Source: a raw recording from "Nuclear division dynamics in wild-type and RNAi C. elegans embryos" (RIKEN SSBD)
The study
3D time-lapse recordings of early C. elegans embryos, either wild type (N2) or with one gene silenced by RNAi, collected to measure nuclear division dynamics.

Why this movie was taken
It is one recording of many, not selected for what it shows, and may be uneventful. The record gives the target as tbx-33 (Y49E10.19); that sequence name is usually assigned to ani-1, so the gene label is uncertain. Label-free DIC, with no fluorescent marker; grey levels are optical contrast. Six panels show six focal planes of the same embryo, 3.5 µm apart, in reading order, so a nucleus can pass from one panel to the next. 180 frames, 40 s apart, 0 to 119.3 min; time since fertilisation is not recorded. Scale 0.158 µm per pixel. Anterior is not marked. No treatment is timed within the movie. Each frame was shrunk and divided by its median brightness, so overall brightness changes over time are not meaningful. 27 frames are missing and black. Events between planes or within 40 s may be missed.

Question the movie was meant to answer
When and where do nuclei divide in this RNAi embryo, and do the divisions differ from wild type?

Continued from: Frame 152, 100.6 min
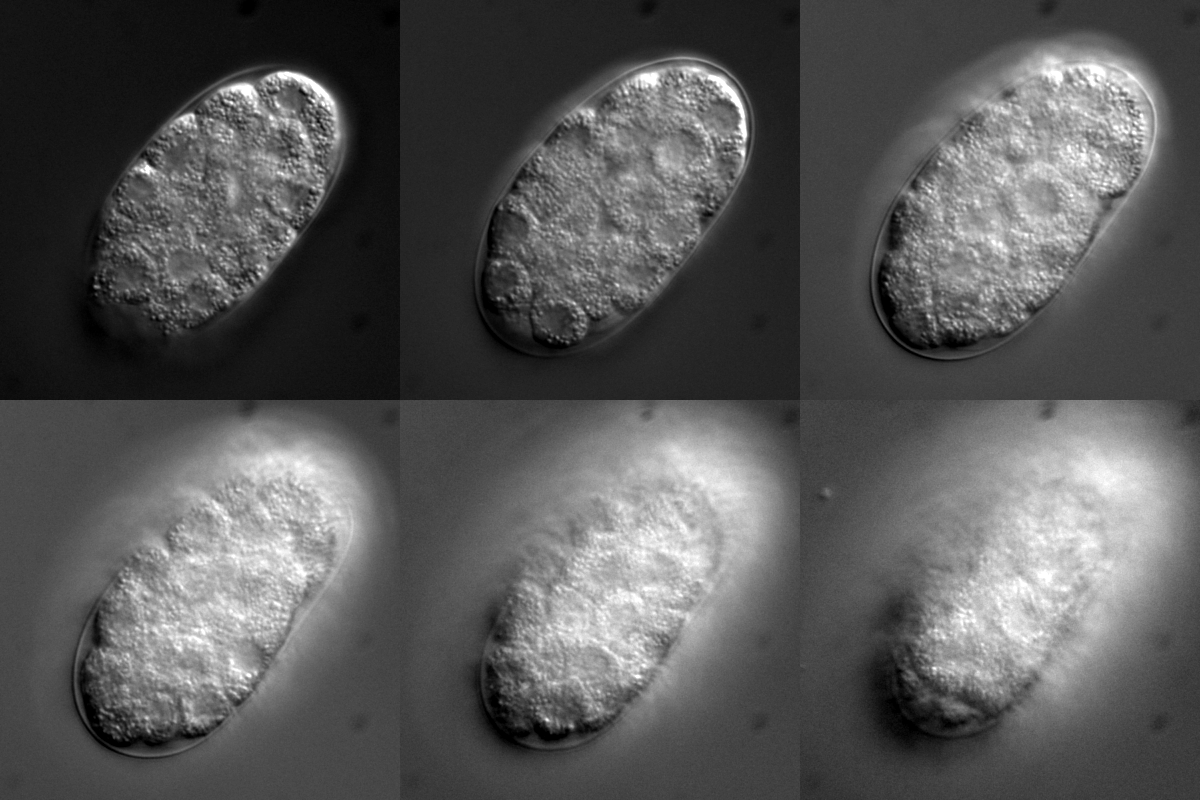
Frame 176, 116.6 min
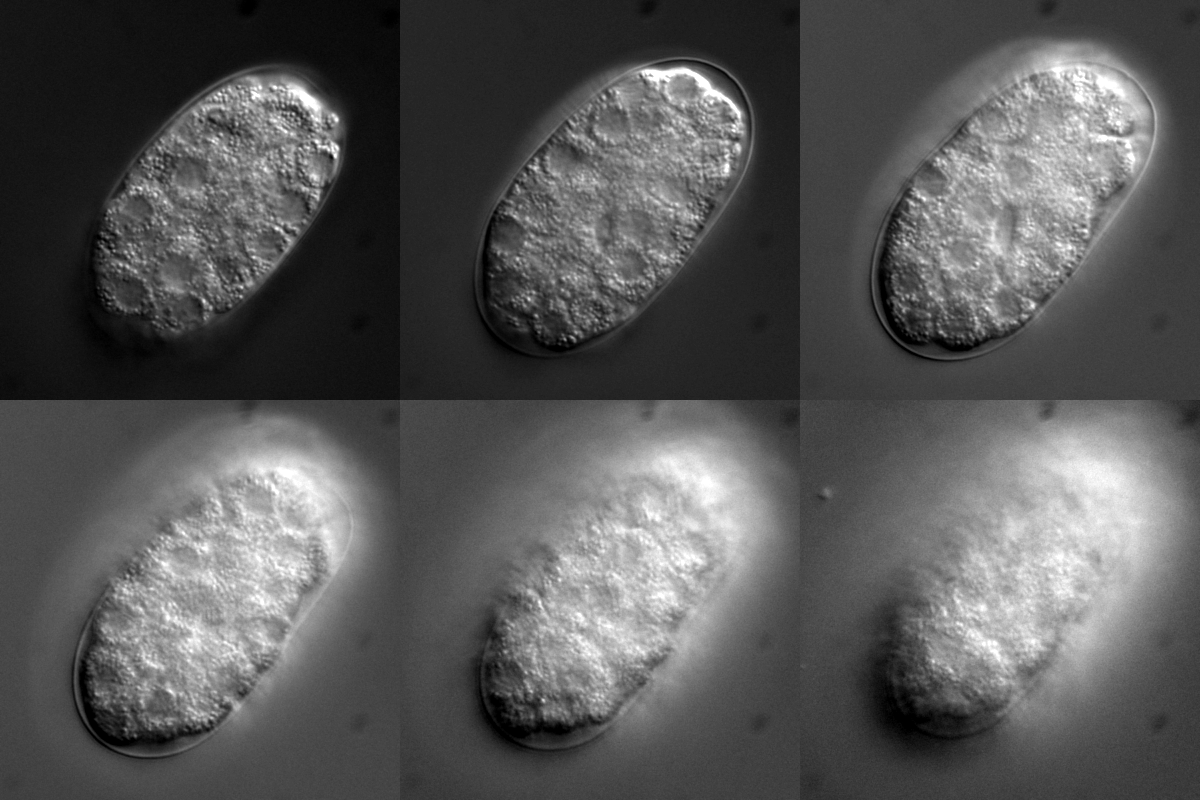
The E daughters have probably ended their long interphase, and cells at the posterior end have divided. Ea's large nucleus in the third plane is sharp at 104.6 min and gone by 107.3, and Ep's in the second plane is clear at 108.6 min and lost by about 112. Movement in depth could hide one, but both vanish within a few minutes, and smaller nuclei lie nearby afterwards. E cleaved at about 64 min, so the interval is roughly 43–48 min, near the wild-type E-daughter cycle of about 40–42 min and about twice that of the MS daughters [PMC4152275]. In wild type this delay depends on high WEE-1.1 expression in E.

A second large nucleus at the posterior tip also disappears by about 112 min. The cells there bulge apart and draw back from the shell, probably through mitotic rounding and furrowing. A sharp cleft separates two rounded posterior-ventral cells in deeper planes from 112.0 min and persists at 116.6, when smaller nuclei occupy the tip. These cells may include D or C descendants, but their lineage is not secure.

A narrow slit in mid-embryo, clear by 114.0 min, is probably a cell boundary or small blastocoel gap. Many cells are back in interphase, without obvious cytokinesis failure.

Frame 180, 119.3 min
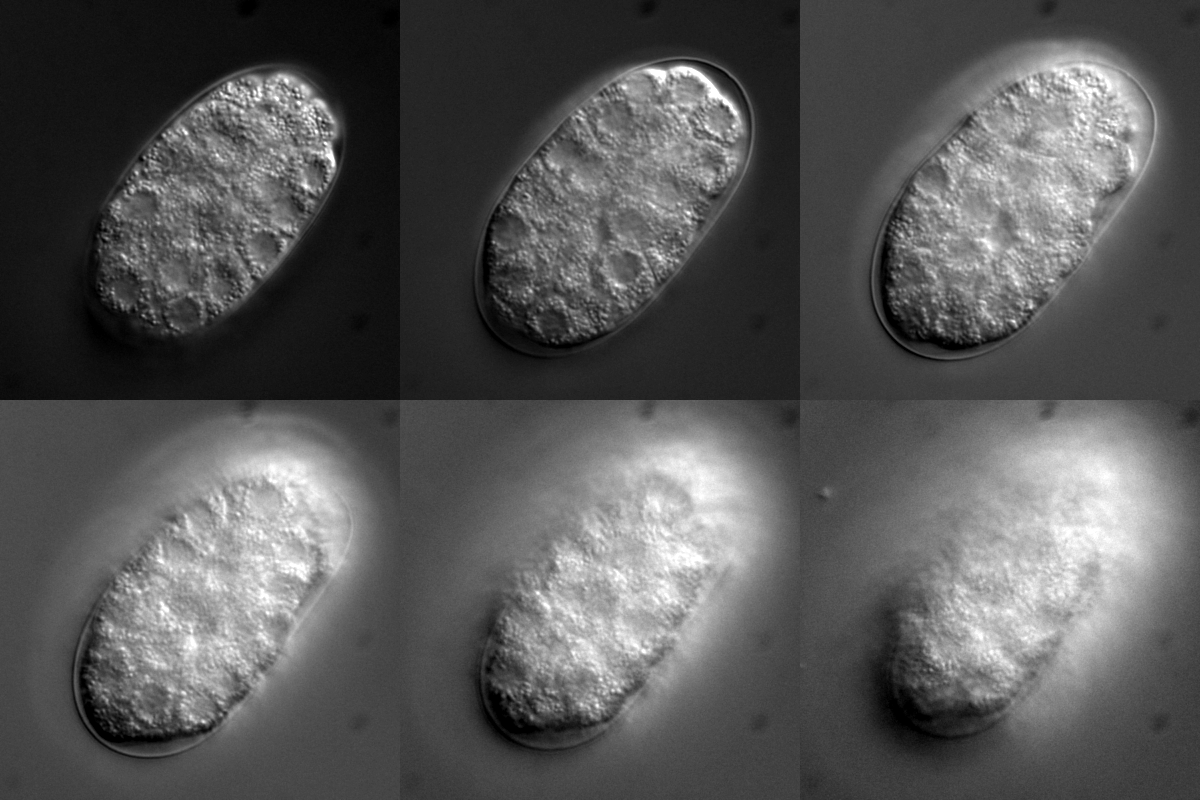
The posterior cells are settling into interphase after their divisions, while a few cells elsewhere may be starting the next mitoses. In the second plane, rounded cells at the posterior tip now hold distinct nuclei, and the posterior-ventral cleft in the third plane has become shallower. Envelope re-formation and adhesion between new daughters probably explain these changes.

Two surface nuclei in the first plane, one mid-embryo and one nearer the anterior, have lost their edges, consistent with envelope breakdown. A third-plane nucleus in the anterior half also fades by 119.3 min. Movement in depth could explain any of these, since nuclei sharpen in neighbouring planes and no spindle is visible. The interior slit persists, shorter in the third plane, so it remains compatible with a cell boundary or small blastocoel gap.

The movie ends with cleavage still proceeding and no clear cytokinesis failure. Division order has followed the wild-type lineage as far as individual cells could be followed, so this embryo gives no sign that silencing disturbed the cell-cycle programme. An uncertain or weak knockdown would look the same.

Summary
A fertilised zygote repeatedly cleaves without growth, using cell polarity to offset spindles and give sister cells different cycle lengths. The pronuclei, apart at 0 min, met by about 5–6 min. By 12.0 min the zygote was cleaving into larger AB and smaller P1. AB entered mitosis at 22.0–23.3 min and furrowed by 25.3; P1 followed, cleaving unequally into EMS and P2 by 28.0. ABa and ABp entered mitosis together at about 35–37 min. EMS furrowed at 42.7–43.3 min and P2 at 46.0–46.7, giving a larger C and a smaller P3. The AB cells broke down their nuclei again at about 52–53 min. MS and E cleaved at about 62–64 min, C at about 68–70 and the eight AB cells at about 72–78. P3 divided at 74–76 min into D and a small P4. Ea and Ep then stayed in interphase and moved inward, probably ingressing, and lost their nuclei at about 106–112 min. The movie ends with many small cells and no clear cytokinesis failure.

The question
Largely answered for the founder cells. The order AB, P1, ABa and ABp, EMS, P2, four AB cells, MS, E, C, eight AB cells, P3 is the wild-type order. The P0, P1, P2 and P3 cuts were all unequal, with the posterior or germline daughter smaller. P1 furrowed about 2 min after AB, as in a wild-type recording of the same collection, and P2 about 3–4 min after EMS. The E daughters' cycle of roughly 43–48 min, against about 20–25 min in AB and C cells, is close to the wild-type 40–42 min [PMC4152275]. No division is clearly delayed, misplaced or failed. Lineages in the last half hour are less secure, 40 s steps hide small differences, and one embryo with an uncertain target cannot exclude a subtle gene effect.

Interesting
1. AB's furrow advanced from its free flank and lagged beside P1 at 26.0 min, closing by 28.0. Other work finds that AB's unilateral closure requires P1 contact, and that blocking ring-directed cortical flow is enough to cause it [PMC10709429]. I am fairly sure of the uneven closure here; its cause is inferred. Imaging NMY-2::GFP with and without P1 would test it in this background.

2. The nuclei of Ea and Ep moved inward between about 80 and 98 min while P4 and neighbours spread over the surface. I am fairly confident that these are the E daughters, which were followed from E's cleavage, and moderately confident of ingression. Labelled membranes and cortical myosin would show whether their outer surfaces constrict.

3. At about 43–48 min ABar rose in depth while ABal and MS sank, but E did not. This suggests differential rolling of the anterior cells. Chiral flows in AB divisions [PMC7394549] or packing could drive it; confidence in the mechanism is low. Tracking nuclei while altering chiral flow would separate these.

4. The zygote's flank indentation was shallow and relaxed by 4–6 min, whereas one wild-type recording showed a clear waist before its pronuclei met. Weak pseudocleavage with successful cytokinesis would fit anillin loss, but also normal variation or an earlier, unrecorded peak; confidence is low. Sequencing the RNAi clone, measuring ANI-1 and comparing more controls would test it.

